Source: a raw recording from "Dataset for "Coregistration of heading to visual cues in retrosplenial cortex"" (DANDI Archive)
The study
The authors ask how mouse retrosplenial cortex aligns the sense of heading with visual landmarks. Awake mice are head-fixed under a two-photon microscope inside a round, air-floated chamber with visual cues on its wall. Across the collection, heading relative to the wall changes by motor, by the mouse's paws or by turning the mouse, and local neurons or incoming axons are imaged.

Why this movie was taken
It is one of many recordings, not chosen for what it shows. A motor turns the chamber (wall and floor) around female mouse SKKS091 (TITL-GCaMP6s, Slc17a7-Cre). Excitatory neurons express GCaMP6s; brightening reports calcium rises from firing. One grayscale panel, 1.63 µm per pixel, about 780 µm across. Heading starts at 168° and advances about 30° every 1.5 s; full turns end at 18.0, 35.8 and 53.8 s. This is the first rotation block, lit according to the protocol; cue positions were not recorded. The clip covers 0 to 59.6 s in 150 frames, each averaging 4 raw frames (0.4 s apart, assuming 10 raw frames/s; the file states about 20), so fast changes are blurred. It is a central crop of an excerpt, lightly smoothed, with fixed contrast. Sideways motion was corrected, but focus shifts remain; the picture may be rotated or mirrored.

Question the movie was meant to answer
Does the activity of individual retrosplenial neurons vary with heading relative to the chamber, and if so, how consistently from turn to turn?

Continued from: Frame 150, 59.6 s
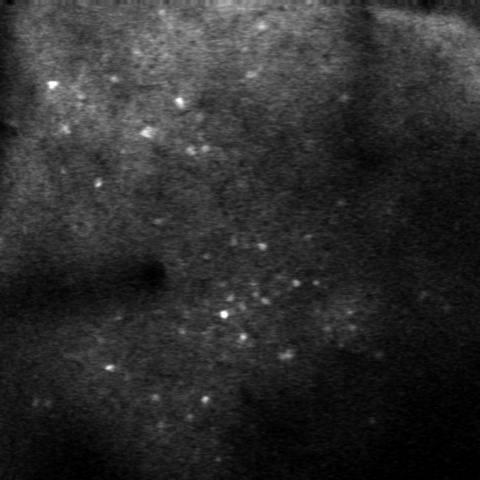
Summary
Retrosplenial excitatory neurons combine visual, head-direction and spatial inputs (other work). Here their firing is read through calcium binding GCaMP6s, while the chamber turns around a still head. Throughout, a small minority of somata is bright, and its membership keeps changing. Some changes outlast any movement and have the kinetics of firing: a soma about 30 µm from the brightest cell rose by 20.4 s and fell by 23.2 s, one beyond the central cluster climbed over about 1 s at 14.8 to 15.6 s, and one in the bright group, dim before, stayed brilliant from 40.0 to 44.0 s.

Much of the turnover is brain movement. The field slips sideways and cells swap at 17.6 to 18.8, 29.6 to 30.0, 44.8 to 45.6 and 52.8 to 54.0 s, with smaller shifts near 6.0, 14.0 and 58.0 s. The plane also stayed displaced from about 29.6 to 44.4 s: of 24 somata bright in the first 26 s, 17 were dim in that period and 10 of those returned afterwards. The brightest soma's fade at 26.8 to 28.8 s, in step with a touching cell and followed by this displacement, is therefore poor evidence of reduced firing.

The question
The movie answers this only partly. Individual neurons change brightness while heading changes, but none is shown to repeat reliably. The soma that rose near 198° on turn two was dim there on turn one. The somata that brightened near 258° to 288° on turns one, two and three were three different cells, and the third was undetectable on turn four. Across about 360 soma-sized spots, turn-to-turn similarity at matched headings averaged near zero (about -0.02), and the number of spots that repeated well was what shuffled turns give. In another recording from this mouse with the chamber still, somata also brightened and dimmed over seconds, so turnover alone does not imply heading. Only about 12% of retrosplenial units were head-direction cells in freely moving mice [PMC10932540], so few tuned cells may be in view. Three full turns, saturation and a plane that differed between turns mean tuning is neither shown nor excluded; motion-checked traces over many turns are needed.

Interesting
1. One soma at the far edge of the field lights at each of the four main movements (18.4, 30.0, 45.2 and 53.2 s), at very different headings, as the field slips sideways. Tissue returning to one displaced depth is much likelier than a heading response; neurons recruited by the movement itself remain possible. Confidence is high that it tracks movement, lower on why. Test: image several depths with a calcium-insensitive red marker, tracking paws and pupil.

2. One central soma is bright for most of the movie and at every heading, yet dips during movements (18.4, 30.0, 53.2 and 58.0 s) and is weaker for much of 30 to 44 s. It may fire tonically, or carry more indicator or calcium, with focus setting its visible changes. Confidence is moderate. Test: check for nuclear filling and compare rotation with rest or darkness, ideally with targeted electrical recording.

3. Thin processes, probably dendrites, join brilliant somata at 30.0, 45.2 and 45.6 s, all during movements. Spikes may carry calcium into them, but the plane briefly reaching them is likelier. Confidence is moderate. Test: fast imaging of soma and process together at a stable depth.

